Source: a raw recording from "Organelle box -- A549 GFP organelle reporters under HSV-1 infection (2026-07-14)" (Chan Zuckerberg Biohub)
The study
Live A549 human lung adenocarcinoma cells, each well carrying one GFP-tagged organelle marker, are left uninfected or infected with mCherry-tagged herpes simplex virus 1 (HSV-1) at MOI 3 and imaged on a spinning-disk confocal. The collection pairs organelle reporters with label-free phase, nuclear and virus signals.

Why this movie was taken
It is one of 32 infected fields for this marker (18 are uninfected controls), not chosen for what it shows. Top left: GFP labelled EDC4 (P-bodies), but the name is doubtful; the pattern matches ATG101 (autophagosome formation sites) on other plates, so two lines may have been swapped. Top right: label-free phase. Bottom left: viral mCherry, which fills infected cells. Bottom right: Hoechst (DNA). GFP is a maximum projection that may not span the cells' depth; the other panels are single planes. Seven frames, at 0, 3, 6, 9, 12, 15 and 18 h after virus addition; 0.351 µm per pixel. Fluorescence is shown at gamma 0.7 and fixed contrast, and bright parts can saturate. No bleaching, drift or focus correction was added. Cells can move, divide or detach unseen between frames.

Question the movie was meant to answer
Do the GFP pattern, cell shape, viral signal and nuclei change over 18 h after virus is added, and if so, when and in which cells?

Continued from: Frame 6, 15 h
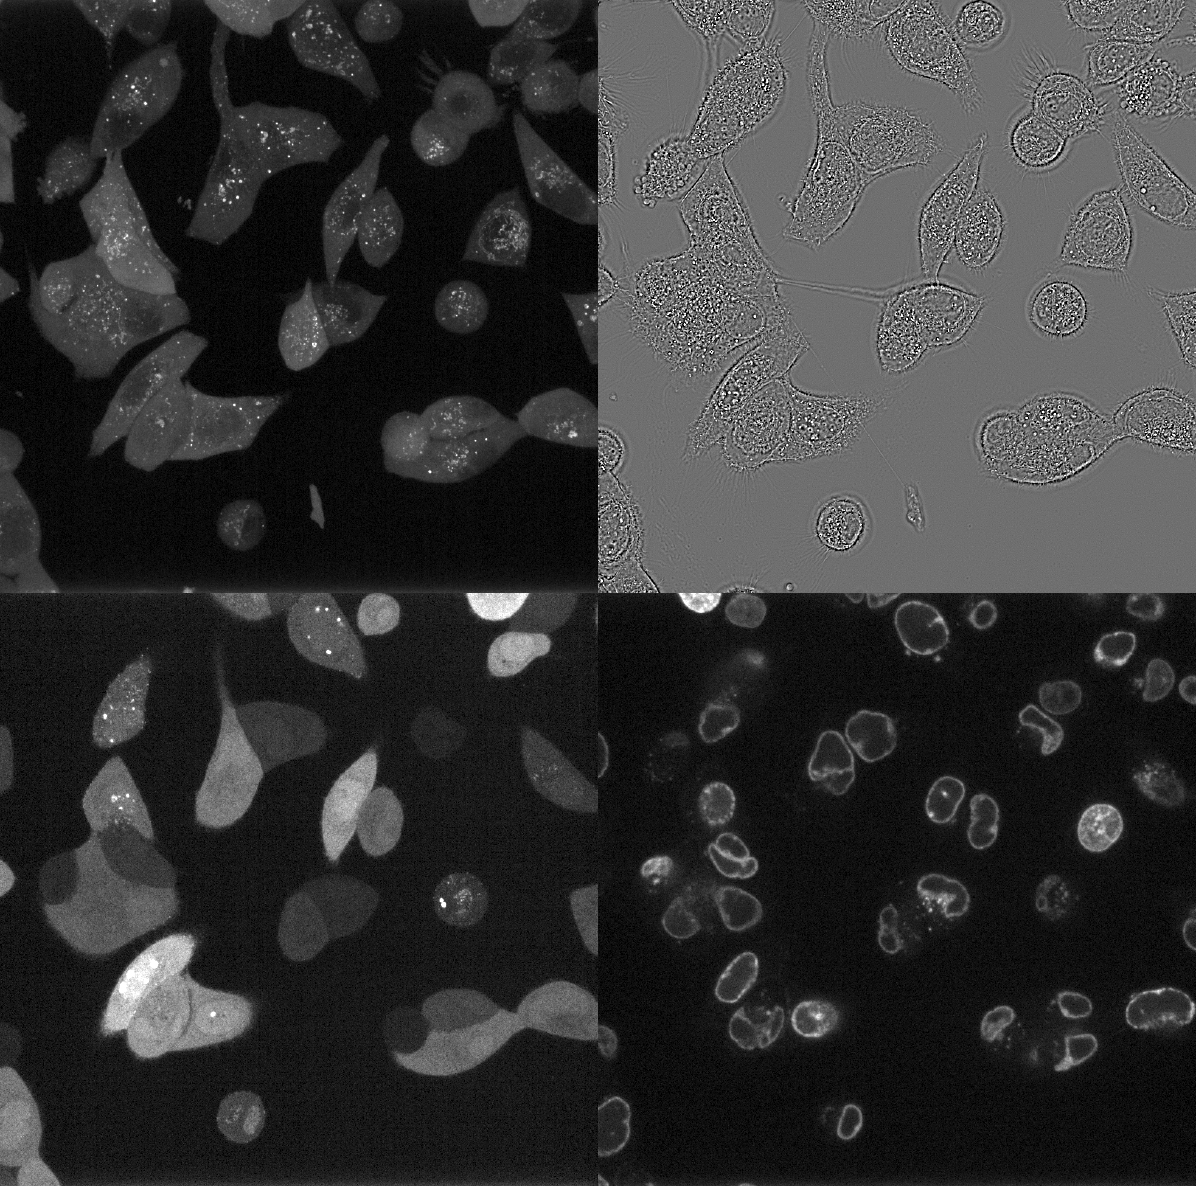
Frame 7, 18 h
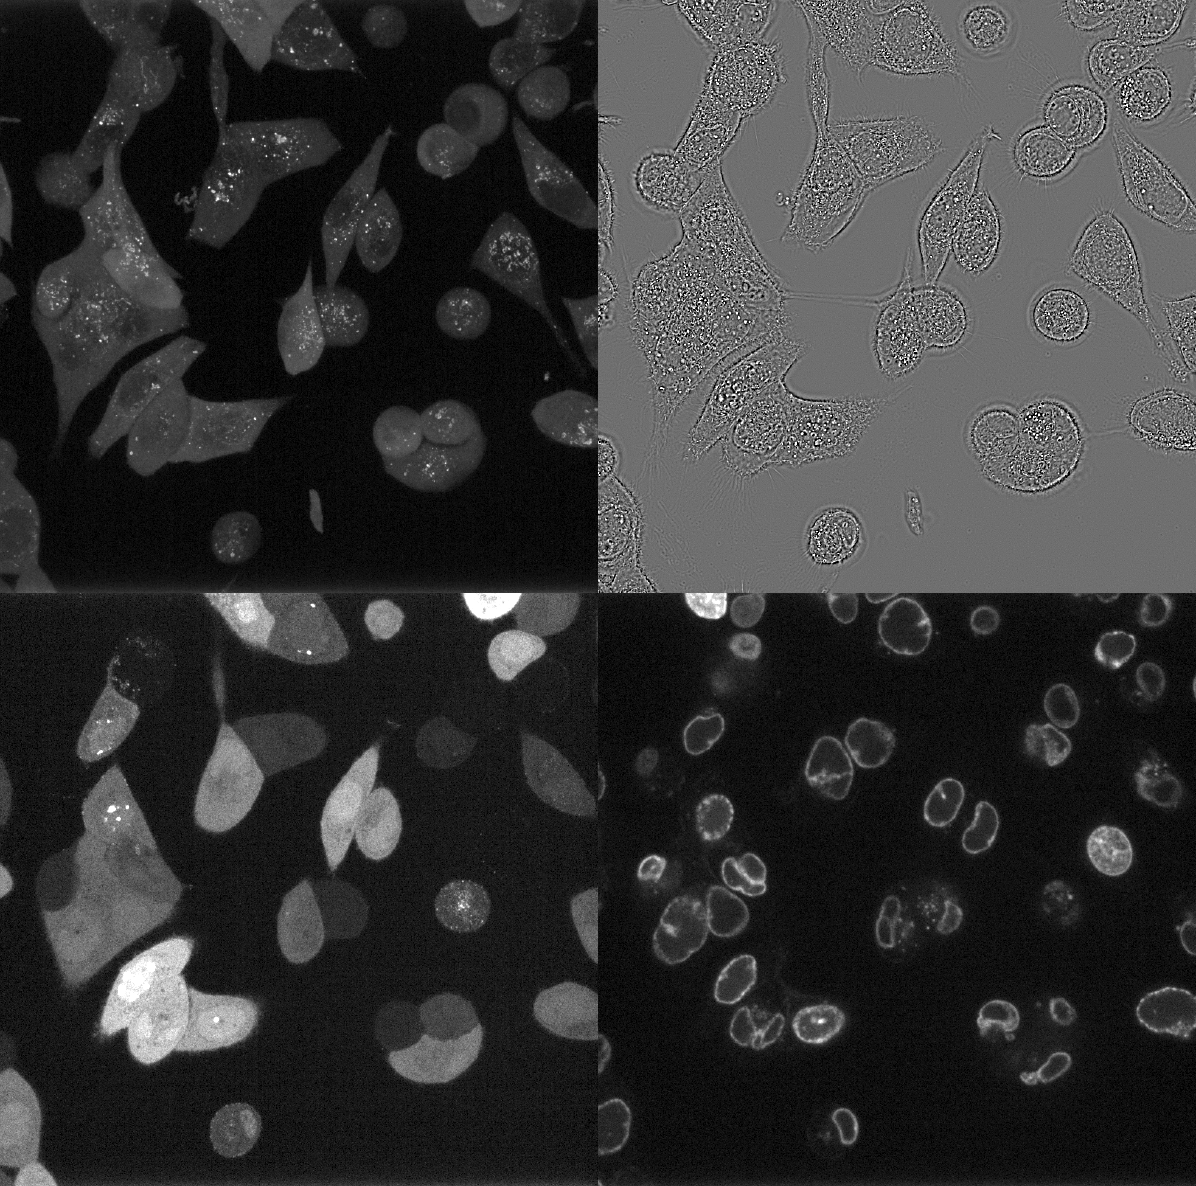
HSV-1 is now in late infection in many cells, and viral product is concentrating further in nuclei. In the crescent-shaped cell, separate mCherry bodies have blended into one broad nuclear mass, though its centre saturates and could hide gaps; its oval neighbour gains bright nuclear lobes. Both fit expanding or merging replication compartments. The top cell, however, drops from about four dots to three, so its increase at 15 h was not a lasting gain in sites.

In the left-hand cluster, the pointed and large cells now have similar mCherry, but most of that levelling was already done by 15 h. The GFP-rich oval cell between them has more than doubled yet still lags at roughly two-thirds of their level. Its former partner, settled away from the cluster, brightened by the same amount, so separate expression explains the rise without fusion, and GFP still outlines the oval cell. The lower-right trio has balled up with sharp mCherry boundaries, arguing against fusion there.

The reporter-negative cell with filled chromatin has re-extended, growing a long tail and coarse, partly ring-like puncta. The spiky cell, now round and nearly free of puncta, has rimmed chromatin with at most a trace of mCherry. Puncta persist in strongly positive cells, so over 18 h they do not track reporter level; the rings mildly favour ATG101, without proof.

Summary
HSV-1 delivers its genome to the nucleus, and in other work builds replication compartments there that merge and push host chromatin outward (PMC6832731). Here the A549 cells made no visible mCherry at 0 or 3 h. At 6 h, at least four expressed it faintly, and a few nuclei had chromatin pressed into a rim. By 9 h at least fifteen cells were positive, about a third of the area cells covered; by 12 h it was two-thirds and by 18 h about 90%. From 15 to 18 h, brightening within cells dominated over recruitment. The stagger probably reflects differences in dose and rate of progression.

As expression rose, chromatin thinned to a shell or to partitions between dark lobes, consistent with growing compartments. Some nuclei also gathered mCherry into bodies that enlarged or merged, most clearly in the crescent-shaped cell. The sheet loosened by 6 h and split into clusters and rounded cells by 9 h, although some cells lengthened again and one GFP-rich cell apparently crossed the gap, leaving a fragment of its tail. The GFP-tagged protein kept its puncta throughout in most cells.

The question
The movie answers it largely for virus, nuclei and shape. mCherry appears between 3 and 6 h and rises to 18 h. Chromatin margination, first clear at 6 h, is widespread by 15 h, mainly in positive cells, and is nearly absent from two uninfected fields. Cell cover falls from 71% of the field at 3 h to 37% at 18 h, while those uninfected fields gain cover and stay flat, so the break-up belongs to the infected well; it also touches reporter-negative cells and can reverse. GFP puncta coarsen or fade in individual cells without tracking mCherry, and their density per cell area shows no steady change. The poorly focused 0 h frame prevents a baseline comparison, and the marker's doubtful identity prevents reading this as P-body or autophagy behaviour.

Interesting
1. Nuclear remodelling and mCherry level separate. The migrating cell had rimmed, partitioned chromatin at 12 h with barely any mCherry, and the right triangular cell stays dim at 15–18 h beside a brighter partner with similar margination. Reporter output may lag or vary independently of genome replication. I am fairly sure of the mismatch, less of its cause. Staining ICP8 or labelling viral DNA with EdC would test it.

2. One cell keeps filled chromatin and no visible mCherry for 18 h, yet contracts, re-extends and ends with coarse puncta. It may have escaped infection, or silenced or blocked the genome, as in the abortive infections described elsewhere (PMC6570482). I am sure of the persistence, not the reason. Viral-genome FISH with ICP4 staining would separate these.

3. mCherry levels out between two cells of the left cluster, mostly between 12 and 15 h, while a small neighbour stays dark. The GFP-rich oval cell among them brightened in step with its former partner outside the cluster, which favours parallel expression; local fusion remains possible but unlikely to be needed. Membrane labelling with faster z-stacks, or mixing cells carrying different cytosolic dyes, would decide.

